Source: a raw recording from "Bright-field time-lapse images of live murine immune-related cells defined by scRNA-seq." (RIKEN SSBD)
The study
Single live mouse cells were filmed in bright field, then isolated by an automated cell picker and profiled by single-cell RNA sequencing, which gave each cell its type. One set covers three cell lines (T cell, leukemia, hematopoietic progenitor), apparently imaged as a mixture (inferred from the file name); the other covers primary CD4+ T, CD8+ T and B cells.

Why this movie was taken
It is one of many single-cell recordings pairing label-free images with a sequencing-defined type; it was not chosen for any event and may be uneventful. This cell was assigned to the T cell line. Nikon Ti2-E, 20x objective, one focal plane, 30 frames, 1 min apart, 0 to 29 min. Grey level is optical contrast and depends on focus; there is no reporter. The field is a 32 x 32 µm crop, apparently re-centred on the cell in each frame (inferred), so travel across the dish cannot be read. Frames of 100 x 100 px were enlarged 4x (0.08 µm per pixel as shown; original sampling 0.32 µm), with one fixed contrast and no frames dropped or averaged. No treatment or control is recorded; medium, temperature and substrate are unknown.

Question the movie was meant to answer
What do the outline, size and internal texture of a single live cell of this type look like in bright field, and do they change over 29 min?

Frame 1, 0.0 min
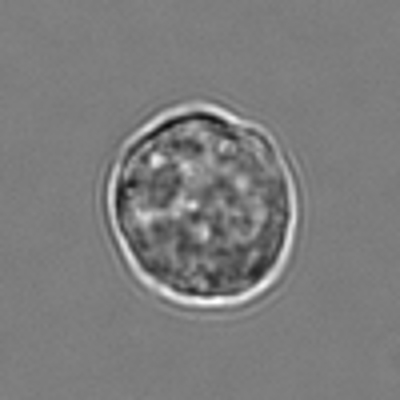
This is a single mouse T-line cell, a lymphoid cell whose large nucleus normally sits in a thin layer of cytoplasm packed with mitochondria, vesicles and ribosomes. Under the membrane, an actomyosin cortex holds tension against the pressure of the cytoplasm. When that balance is even, the cell stays round; when the cortex weakens or polarises locally, T cells bleb, or form a leading edge and a uropod. The recording asks how much outline, size and texture vary over half an hour in one living, unlabelled cell whose identity comes from its RNA.

At the start the cell is rounded and unpolarised, about 15 by 16 µm, with no lamellipodium or uropod in this focal plane. That is about twice the diameter of a resting primary mouse T cell, as expected of a growing, cycling line, though its cell-cycle stage cannot be read here. Its sharp, continuous margin suggests an intact membrane. One shoulder bulges gently beside a shallow notch, probably where the cortex is locally weaker or pushing outward. Inside, compact refractile spots are probably vesicles or lipid droplets, and the mottling mixes organelles with chromatin; no nuclear boundary can be traced with confidence. No cleavage furrow or apoptotic fragmentation is visible.

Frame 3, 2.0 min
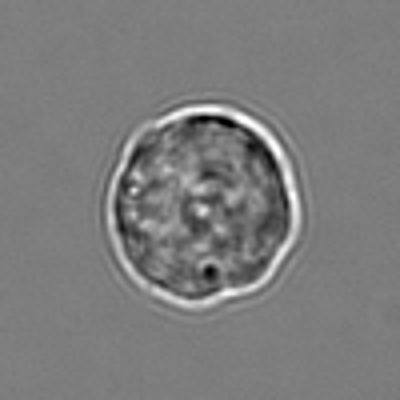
The T cell is remodelling its cortex from minute to minute without polarising or changing size. The original shoulder bulge persists with a sharper notch at 1 min while a small, faint-edged bulge appears at the opposite end. By 2 min the shoulder has smoothed out, the far end carries a shallow indentation, and another low bulge has formed on the flank across from the old shoulder. This turnover fits weak blebbing: pressure probably pushes the membrane out where the cortex is thin or detached, then actin reassembles beneath it and myosin pulls it back. Small ruffles, or the cell rolling, could contribute, and one focal plane cannot separate them.

The internal pattern is also rearranged, too much to follow most spots individually. A dark, ring-edged body near the indented end, faint at 1 min, is distinct by 2 min; it is probably a vacuole or droplet entering focus rather than newly made. Steady size and a continuous margin argue against swelling or lysis.

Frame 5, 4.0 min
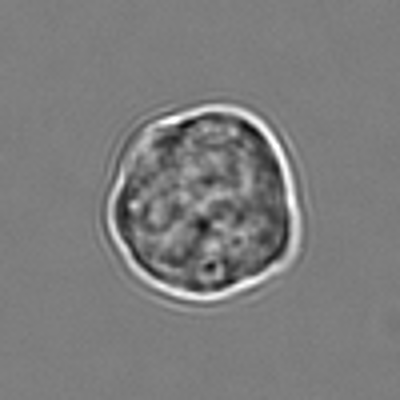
The T cell keeps remodelling its cortex, still without choosing a front. The indentation beside the dark body shallows by 3 min and has rounded out by 4 min, but at 3 min another notch, about 0.2 µm deep, dents the neighbouring flank and leaves a corner bulge between them. By 4 min this notch has also smoothed out. The flank with a low bulge at 2 min is nearly straight at 3 min, then carries a pale segment, about 5–6 µm across, between two notches at 4 min. Its margin is thin and faint, a dark band sets off its interior, and it stands no further out than before, so it could be a shallow bleb at its start: membrane parting from cortex as cytosol enters ahead of larger organelles. A ruffle or focal tilt remains possible. If the cell has not rolled, the return to this flank suggests a persistently weak patch.

The dark body stays near the same end, smaller at 3 min and a dark core in a bright ring at 4 min. This supports one lasting vacuole or droplet shifting through focus, while the surrounding texture keeps rearranging. Diameter remains about 15–16 µm, so these are local shape changes without clear swelling or shrinkage.

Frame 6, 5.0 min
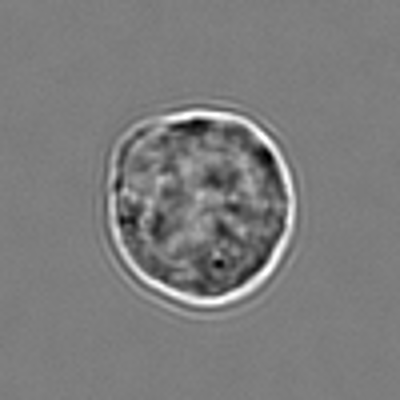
The T cell is pushing the same flank further out, and this fills the notches and leaves a nearly round outline. The margin over the pale segment of 4 min now stands about 1 µm further from the cell centre, so its bulge has grown rather than been absorbed. The two notches beside it have largely gone, and across the cell the angular corner has flattened, as expected if cytoplasm is redistributed at constant volume.

A bright arc runs roughly 1 µm inside the advanced margin, separated from it by a dark crescent, and lies about where the cell's margin was a minute earlier. That is where an old cortex would remain if membrane had lifted off and spread sideways as a bleb. It could still be the boundary of the organelle-rich cytoplasm, or an optical fringe from a sloping edge; only an actin label would decide.

The dark body persists near the same end but has lost its bright ring, probably through a small focal shift. The surrounding texture has rearranged again, while size stays about 14.5 by 15.5 µm, with no sign of lysis.

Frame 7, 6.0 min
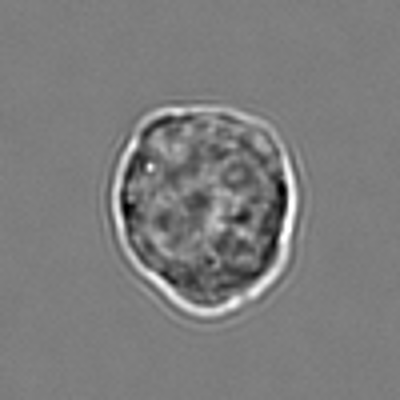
The T cell has drawn back the flank that advanced at 5 min, by about 0.5 µm, while yielding at several other places. The end nearest the dark body now pushes out as a blunt bulge about 7 µm wide, and the opposite end has two low shoulders, each meeting the flank at a shallow notch. The long axis grows from about 15.5 to 16.5 µm while the width hardly changes, too little to call polarisation. The thin, faint margin over the shoulders, and a pale pocket set off by a dark band in one of them, resemble the pale segment at 4 min.

The bright arc beneath the 5 min bulge is gone as its margin retreats. An old cortex could disassemble within a minute as a new one forms and pulls the membrane in, but rolling or refocusing would also remove the arc.

The dark body has faded, while a compact bright spot and a ring about 2 µm across have appeared elsewhere. These are probably vesicles or droplets shifting through focus, though the ring could be a nucleolus.

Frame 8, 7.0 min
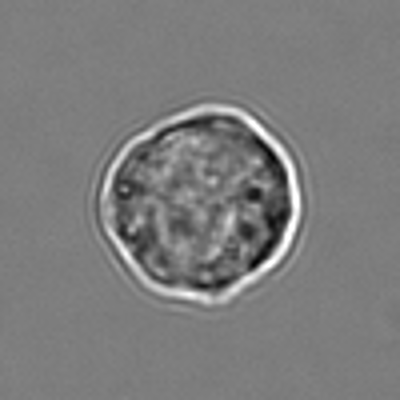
The T cell has drawn in its blunt bulge and rounded up again, so the slight elongation at 6 min was short-lived. The margin at that end retreats by nearly 1 µm. Along the former long axis the cell shortens from about 16 to 15.5 µm, while its width grows from about 14 to 15.5 µm, which fits cytoplasm being redistributed as the cortex contracts at one end and yields at a flank. A small peak flanked by straight edges remains where the bulge was, and the widened flank has the thin, faint margin of earlier shallow bulges.

The cell may also have turned. The bright spot, now probably the pale-cored, dark-rimmed body near the margin, and a dark body across from it are both displaced around the cell in the same direction, by roughly 25°; the two low shoulders may have followed. Both bodies also end about 1 µm further from the centre, which flat turning alone would not do, so tilting or flow must contribute if the matches hold. Rolling would then explain part of the rearrangement and make a persistently weak cortical patch less secure. The ring is no longer visible, leaving vesicle or nucleolus undecided.

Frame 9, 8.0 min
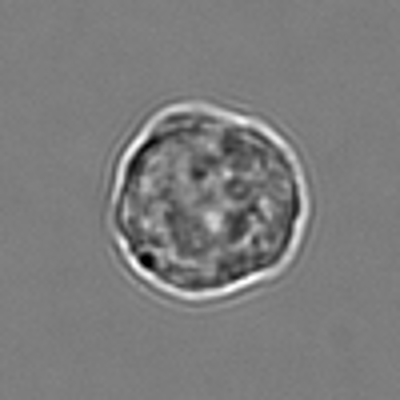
The T cell has retracted one protrusion and started another, so its cortex is still yielding locally without settling on a front. The small peak left at 7 min has smoothed into the contour, while the opposite side pushes out a low bulge about 7 µm wide and about 0.75 µm high between a notch and a flattened shoulder. Overall diameter stays near 15.5 µm, which fits cytoplasm being redistributed rather than the cell swelling.

Thin dark and bright arcs run beneath the new bulge, about 1–1.5 µm inside its margin, with a paler layer outside them. This resembles the 5 min arc and suits membrane lifted off an older cortex, but optical fringes from a sloping edge could look similar.

A very dark body, just over 1 µm across, now sits against the margin. If it is the pale-cored body from 7 min, refocused, it has travelled about 6 µm around the cell in a minute, so a different body coming into focus is as likely. A 2 µm ring is visible again inside, close to its 6 min site and displaced slightly the opposite way around the cell. If it is the same ring, it persisted out of focus, and simple in-plane rolling cannot account for both matches.

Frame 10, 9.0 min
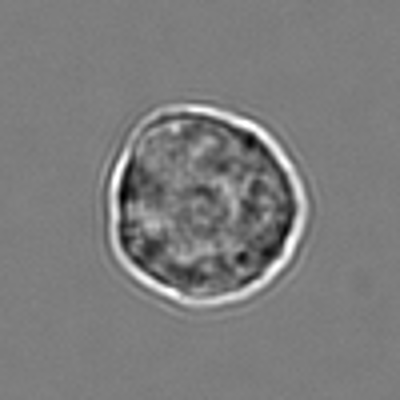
The T cell's bulge rises further instead of being pulled back, and its crest moves along the margin. The low bulge of 8 min has become a rounder shoulder about 0.4 µm higher and about 3 µm further along, now with the thin, faint edge of the earlier shallow bulges. A bright arc still runs about 1 µm beneath it. The detached membrane may be spreading sideways as cortex reforms behind it, but the cell may also have turned: the dark band beside the bulge shifts the same way, by about 25–30°. The adjoining notch has straightened out, and the shallow concavity across the cell has filled. Diameter stays near 15.5 µm.

The very dark body is no longer at the margin. A paler dark patch lies about 1 µm inward of its old site and could be the same body out of focus; if so it barely took part in the 25–30° shift, which favours local cortical change over turning. Faint concentric arcs now occupy the cell centre, within finer texture bordered by coarser dark material along two sides. That could be nucleus and nucleolus with organelles crowded around them, but no nuclear envelope is traceable.

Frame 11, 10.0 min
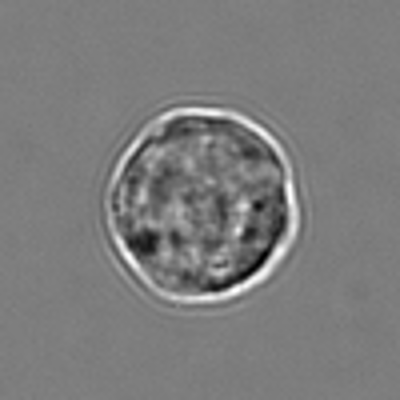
The T cell has pulled in its rounded shoulder while yielding on two other flanks, so its weak zone did not simply keep moving along the cortex. The shoulder is now a nearly straight edge, with a small pale pocket between the margin and an inner dark band. This fits a shallow bleb being retracted as actin reassembles beneath it, though a sloping edge could produce the same layering. One adjacent flank bows out with a thin, faint margin; across the cell, a low bulge has formed beside a shallow concavity. Diameter is about 15–15.5 µm, too small a difference to claim volume loss.

A dark patch near the margin stays in nearly the same place and becomes darker, probably clustered organelles coming into focus. If it is the same patch, it argues against a large in-plane turn this minute. The central arcs have gone, so they give little support for a nucleolus; refocusing or tilting could hide one.

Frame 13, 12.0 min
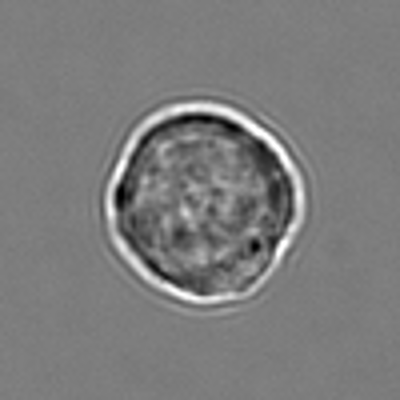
The T cell yields on a new flank by 12 min, while the flank already bowed out at 10 min changes its look more than its shape. At 11 min that first flank has a thin, faint margin over a small ring-like vesicle and a bright inner arc, but it stands no further out than before. By 12 min its margin is thick and sharp, again without drawing in. On the far side a bulge about 5 µm across rises by roughly 0.6 µm beside a concavity, which fits a shallow bleb, though tilt could contribute. In T cells made to bleb by Arp3 loss, expansion takes about 19 s and retraction about 32 s (PMC7028084). One frame a minute therefore cannot follow such a cycle from start to finish.

From 10 to 11 min, two dark bodies shift about 10–20° around the cell and move apart, with bright neighbours probably following, while the dark patch opposite barely moves. This argues against rigid in-plane turning and suggests local cytoplasmic flow or tilting.

Apparent diameter rises to nearly 16 µm, but the thicker margin and softer texture point to a focal shift, so swelling is not established.

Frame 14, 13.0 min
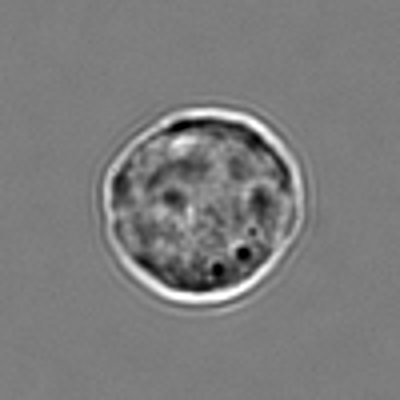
The T cell has pulled in the small bulge of 12 min and filled the concavity beside it, while two other stretches of cortex yield. Thick, sharp margin replaces the bulge's thin edge, consistent with membrane drawn back by actomyosin. The next flank carries a shallow pocket bounded by a bright inner arc about 1–1.5 µm below the membrane, possibly a new bleb, though a sloping edge could do the same. Across the cell, a flank flattens between two low shoulders, with a thinner margin. Diameter stays near 15.5–16 µm, giving no evidence of swelling.

Two round, very dark bodies, each about 1 µm across, now lie beneath the retracted bulge, with a smaller one nearby. The largest is probably the single body of 12 min, displaced about 1 µm; the others probably came into focus rather than formed. Their compactness suits lipid droplets or vesicles. A blurred 1.5 µm dark spot deeper inside could be a nucleolus or clustered organelles.

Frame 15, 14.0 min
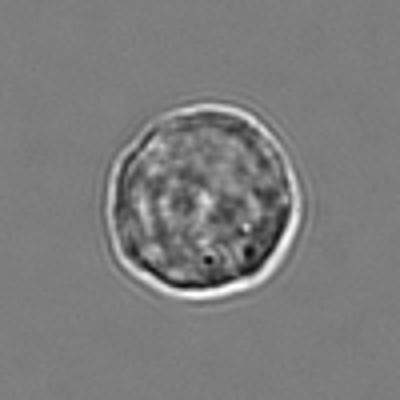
The T cell has closed the shallow pocket seen at 13 min and yielded along a broader stretch of cortex, still without forming a front. A thick margin lined by a dark band replaces the pocket and its inner arc, consistent with a small bleb recovered by actomyosin within about a minute. The side that had that firm, dark-lined edge at 13 min now bows out slightly from a new shallow notch. Its margin is thin and faint, over layered bands roughly 1–1.5 µm deep. Membrane detachment could do this, as could tilt. Diameter is about 15.5 µm, with no convincing volume change.

The two dark bodies persist, supporting discrete droplets or vesicles, but their spacing grows from about 2.4 to 3.3 µm. In-plane turning alone cannot separate them, so cytoplasmic flow, independent motion or tilting must contribute. Both look smaller, probably through refocusing. The deeper dark spot has become a diffuse patch within a broken bright ring, leaving nucleolus or organelles unresolved.

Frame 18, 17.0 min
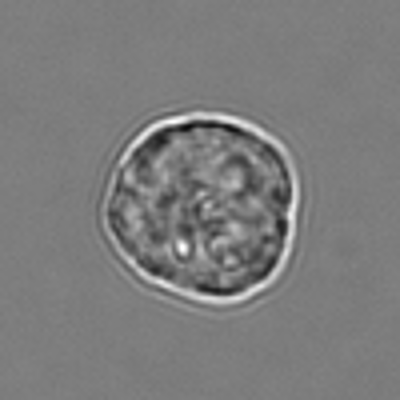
The T cell firms its broad weak stretch of cortex, then yields elsewhere, and ends the interval more angular than it began. By 15 min most of that stretch is dark-lined, consistent with actomyosin recovery, but one end of it pushes out about 0.4 µm as a rounded corner while a neighbouring flank thins. By 16 min the corner has drawn in, leaving a distinct notch beside it, and the rest of the outline is rounder. By 17 min the notch has gone; the thinned flank, which had firmed up, pushes out about 0.4 µm as a blunt, thin-edged corner, and a slight notch dents the opposite side. Size stays near 14.5 by 15.5 µm, favouring redistribution over swelling.

From 14 to 15 min, one dark body and a nearby bright spot barely move while the outline changes, so the cortex remodels here without the whole cell turning. At 16 min two compact bright spots lie about 3 µm apart, one of them probably the earlier spot about 1 µm away, and a larger dark body, about 1.5 µm across, has appeared against the margin near where the slight notch later forms; a link is only a guess. By 17 min none is recognisable, and a bright, dark-rimmed body lies over 5 µm from the old spot. Tilting, flow or refocusing could explain this; droplet or vacuole remains open.

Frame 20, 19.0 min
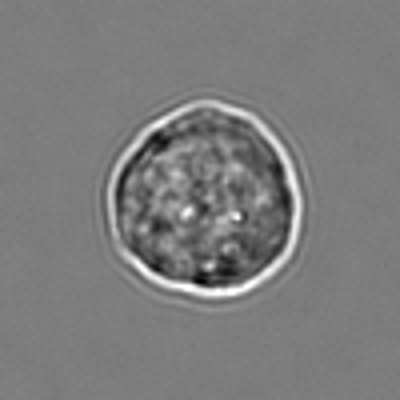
The T cell holds one flank out for about a minute, draws it in, then yields next door, still without forming a front. The opposite notch of 17 min has filled by 18 min and the blunt corner has softened, but that flank still stands as far out. It now merges into a low shoulder with a faint margin over a dark band 1.5–2 µm inside. By 19 min the flank is flatter and dark-lined, as expected if actomyosin drew the membrane back, while the adjoining end rises about 0.5 µm into a blunt peak over layered arcs. Cytosol probably moved into a new shallow bleb, though tilt could contribute. Diameter remains about 15–15.5 µm.

A dark patch at the cortex by that shoulder stays nearly in place from 17 to 19 min, arguing against much in-plane turning. Yet between 18 and 19 min two bright bodies, about 4 µm apart, and a third deeper structure probably shift together by roughly 2 µm, keeping their spacing. Shared motion suggests bulk cytoplasmic flow or rolling out of plane, rather than independent vesicle transport. Whether either body is the bright one of 17 min is unclear.

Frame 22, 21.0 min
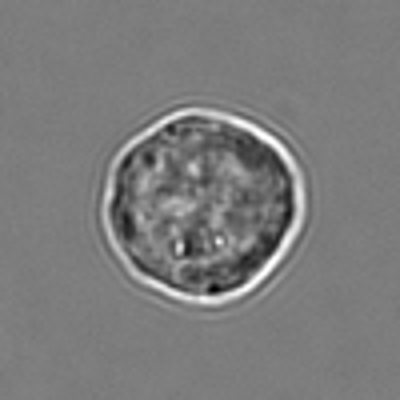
The T cell raises and recovers a shallow bulge within about two minutes, one of its clearest cycles so far, again without forming a front. The blunt peak of 19 min broadens at 20 min, at unchanged height, into a cap about 6 µm wide that meets firm cortex at distinct shoulders. Its thin, faint margin and pale interior lie over a dark band about 2 µm down, as expected if membrane lifted off and cytosol entered ahead of organelles. By 21 min a thick margin about 0.3 µm further in has replaced the cap, leaving a blunt corner and a faint inner line, consistent with actomyosin recovery. Diameter stays near 15.5–16 µm, so swelling is not established.

The two bright bodies probably persist, though one is hard to recognise at 20 min. As the cap recovers, the clearer one shifts about 2 µm away from it, and the other is probably displaced the same way, perhaps carried by cytoplasm pushed back or by rolling. Between 19 and 21 min their spacing falls from about 4 to 3 µm, so they do not move strictly as one; independent movement, uneven flow or tilt must contribute.

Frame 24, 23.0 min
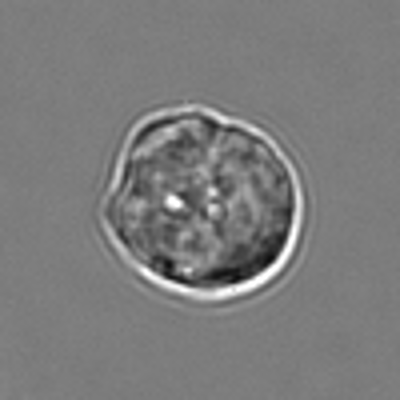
The T cell rounds up, then yields across its broadest stretch so far while the opposite cortex firms. At 22 min the blunt corner has softened and only a shallow dent marks one flank. By 23 min the dent has filled beneath a thick, dark-lined margin. Across the cell a cap about 10 µm wide has risen by about 0.6 µm between a sharp notch and an indentation, with a small pointed bulge beside it. The cap's pale inner band fits cytosol entering beneath lifted membrane, though a sloping edge could mimic it. Size stays near 14–16 µm, favouring redistribution over swelling.

The two bright bodies move less than 1 µm between 21 and 22 min. Three bright spots are visible at 23 min. If the brightest and the dark-rimmed one are the same pair, they have moved about 4 and 2.5 µm toward the cap's side, keeping a spacing near 3 µm. Contraction of the firmed cortex may have driven cytoplasm that way, as in pressure-driven blebbing, but out-of-plane rolling would also carry them together. One minute of asymmetry does not establish polarisation.

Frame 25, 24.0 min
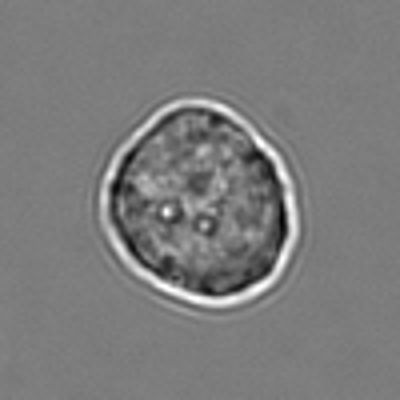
The T cell draws in part of its broad cap and pushes out next to it, so the 23 min asymmetry is reshaped rather than simply undone. The cap's pale inner band, the notch and indentation at its ends and the small pointed bulge are gone, and its crest has dropped by about 0.2–0.3 µm into a straighter flank. Beside it, where the indentation and the cap's end lay, the margin now rises by about 0.5–0.9 µm as a blunt apex. The notch and pointed bulge may have been smoothed by actin reassembling and myosin evening out tension, while pressure found a new weak place alongside. The opposite cortex has lost part of its deep dark band and also stands slightly further out. The cell is about 16.5 by 14.5 µm, a modest elongation like that at 6 min. The margin thickens almost all round, so a focal shift probably contributes, and swelling is not established.

The two bright bodies are now compact cores in dark rings, supporting round vesicles or lipid droplets. They shift about 1 µm away from the cap's side, as at 21 min, while keeping a spacing near 3 µm. A dark clump at the cortex barely moves, arguing against much in-plane turning; local cytoplasmic backflow or tilting fits better.

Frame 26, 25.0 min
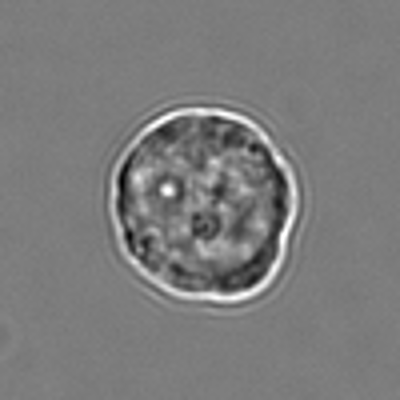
The T cell has rounded off the blunt apex of 24 min and is yielding at the opposite end and flank, so the cortical cycle continues without a front. Two low lobes, about 6 and 8 µm wide, meet at a notch. They lack the clear pale layer of the larger caps, and dark material lies close beneath both. Membrane may be bulging together with its cytoplasm, or organelles may already have refilled shallow blebs. Apparent diameter falls to about 15 µm, but the margin thins all round, so refocusing could account for the loss.

The brighter body, still a compact core in a dark ring, shifts about 1.7 µm toward the recovered apex. The second body probably remains in place as a dark, ringed structure about 2 µm across. Their spacing grows from 3 to 4 µm and their contrast changes differently, favouring separate droplets or vesicles at different depths. The cortical dark clump may have shifted in the same rotational sense as the brighter body, so partial turning or tilting could contribute, but its match is uncertain.

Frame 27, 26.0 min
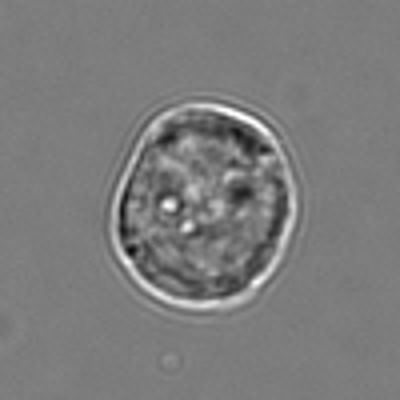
The T cell has merged its two lobes into one smooth, broad end, so this episode of local yielding also ends without a front. The notch between the lobes has filled, consistent with cortical tension evening out there. The cell lengthens from about 15.5 to 16 µm and narrows from about 14.5 to 14 µm, and one flank straightens. That is no more than the short-lived elongations at 6 and 24 min, too little to call polarisation, and its narrowing argues against swelling. A soft, faint margin along part of the broad end, with layered bands 1–1.5 µm inside, could mark a shallow new bleb or a sloping edge.

The brighter body shifts about 1 µm toward this end. The second, dark and ringed at 25 min, is probably the bright core now nearby; their spacing falls from about 4 to 2 µm. That contrast reversal fits one droplet or vesicle moving through focus. Cortical dark spots on opposite sides shift about 1 µm in opposing rotational senses, if matched correctly, arguing against simple in-plane turning and favouring uneven cytoplasmic flow or tilting.

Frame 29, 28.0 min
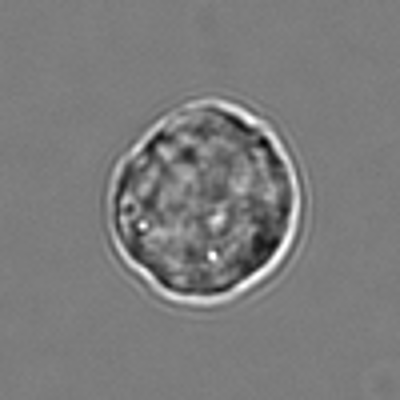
The T cell yields along one flank at 27 min and draws it in by 28 min, continuing its cortical remodelling without a front. The flank pushes out between a corner and a notch about 5 µm apart, over a pale inner band, as in earlier shallow bulges, while the broad end narrows to a firm, straight-sided wedge. The margin fades over more than half of the outline at 27 min and recovers nearly everywhere by 28 min. A focal shift or tilt therefore probably contributes, and the thin edge says less about local membrane detachment than it did before. By 28 min a thick, dark-lined margin restores the flank, and shallow dents appear at three other places. Size stays near 15 by 16 µm, giving no sign of swelling.

From 26 to 27 min the two bright bodies move about 3 µm together toward the narrowing end, keeping their spacing near 2 µm. A dark cortical spot barely shifts, so in-plane turning is unlikely; cytoplasmic flow or tilting fits better. A very dark body, over 1 µm across, stands out toward the opposite end at 27 min and is no longer distinct by 28 min, probably passing through focus. By 28 min one bright core probably stays in place. The other is either a nearby blurred patch, refocused, or the new bright core at the margin nearly 5 µm away, which I cannot resolve.

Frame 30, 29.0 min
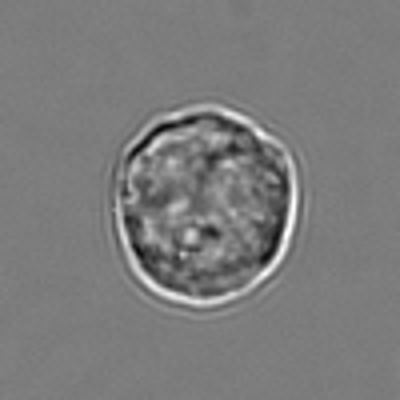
The T cell ends the recording still yielding and recovering around its cortex. The dents at one end fill into a smooth, rounded contour under a thick margin, consistent with cortical tension evening out there. At the other end, one side carries a dark band over a bright arc about 1.5 µm inside the margin; across from it, a thin-edged shoulder rises beside a notch. Both could be shallow blebs over older cortex, or sloping edges. Size falls slightly, to about 14.5 by 16 µm, within earlier focal variation.

The bright core and the blurred patch probably shift together by about 2.5 µm, their spacing falling from 3 to 1.7 µm, while dark cortical material barely moves. Uneven flow or tilting again fits better than in-plane turning. The core at the margin is lost, so its identity stays open.

Over 29 min, outline and texture changed from minute to minute, but overall size stayed similar, with no sustained polarity, division or lysis visible. Actomyosin-driven blebbing remains the likeliest explanation, though unproven without an actin label.

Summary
This mouse T-line cell stays rounded while its outline repeatedly yields and recovers at changing sites. Weak blebbing is the likeliest mechanism: pressure lifts membrane where the actomyosin cortex is thin or detached, cytosol enters, then actin reassembles and myosin pulls the membrane back. Tilting or rolling of a slightly uneven cell could produce part of the same picture. The cell starts about 15 by 16 µm with one shoulder bulge (0 min). Most bulges are 5–10 µm wide but rise only about 0.5–1 µm. One flank advances about 1 µm at 5 min, leaving a bright arc where its margin had been, and draws back in part at 6 min. Other clear examples are an end that rises at 19–20 min and falls by 21 min, and a cap about 10 µm wide at 23 min, partly drawn in at 24 min as a blunt apex rises beside it. Slight elongations at 6, 24 and 26 min each reverse, and none becomes a lasting front. Inside, refractile bodies, probably droplets or vesicles, move by up to about 3–4 µm per minute if matched correctly, sometimes while cortical material barely shifts, which suggests uneven cytoplasmic flow or tilting. The cell ends about 14.5 by 16 µm, with its outline still changing (29 min).

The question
The movie answers partly. This T-line cell has a rounded, continuous outline broken by shallow bulges, corners and notches, and it changes every minute (0, 5, 7, 23 and 29 min). Its apparent size stays near 14–16.5 µm across, with variation no larger than focus and tilt could produce, so small volume changes cannot be excluded. The outline at one minute barely predicts the next and no longer predicts the one after, so one frame a minute is too slow to follow single bulges. Its texture is mottled with compact bright or dark bodies, and it rearranges almost completely each minute: two very dark bodies are distinct at 13 min, bright ones at 23 min. How much of that is real movement rather than refocusing or rolling is unresolved, and no nuclear boundary is traceable. One cell cannot show what is typical of the type: three other cells of this line, measured the same way, average about 11–13 µm across against about 15 µm here, and two of them keep a more recognisable interior from minute to minute.

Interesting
1. Many bulges change or disappear between consecutive frames (20–21, 23–24 min), though a flank at 17–18 min stays out for a minute. Blebs take about 19 s to expand and 32 s to retract in T cells lacking Arp3 (PMC7028084), and 10–30 s then 1–2 min in general descriptions (PMC4632591), so successive frames here may show different blebs. The broad, low relief also differs from balloon-like blebs. This could mean cortical contractility near the blebbing threshold, from the line itself or from handling. I am moderately confident in weak blebbing, unsure of its cause. Image F-actin and membrane together every few seconds, then inhibit myosin II with a non-phototoxic blebbistatin derivative (PMC4886532).

2. Bright bodies shift toward the broad cap's side as it rises and away as it is reshaped (23–24 min), as one clearly did when the smaller cap recovered at 21 min. Bulges may drive cytoplasmic flow. Confidence is low, because matching is uncertain and rolling could mimic it. Fast three-dimensional imaging of labelled organelles and membrane would separate flow from rolling.

3. Compact bodies about 1 µm across appear dark or bright at different times (13, 23 min), and one probably reversed contrast (25–26 min). They could be lipid droplets, reflecting lipid storage, or vesicles. I am fairly confident they are discrete bodies, not of their identity. Stain with BODIPY 493/503 and a lysosomal dye, with focal stacks.

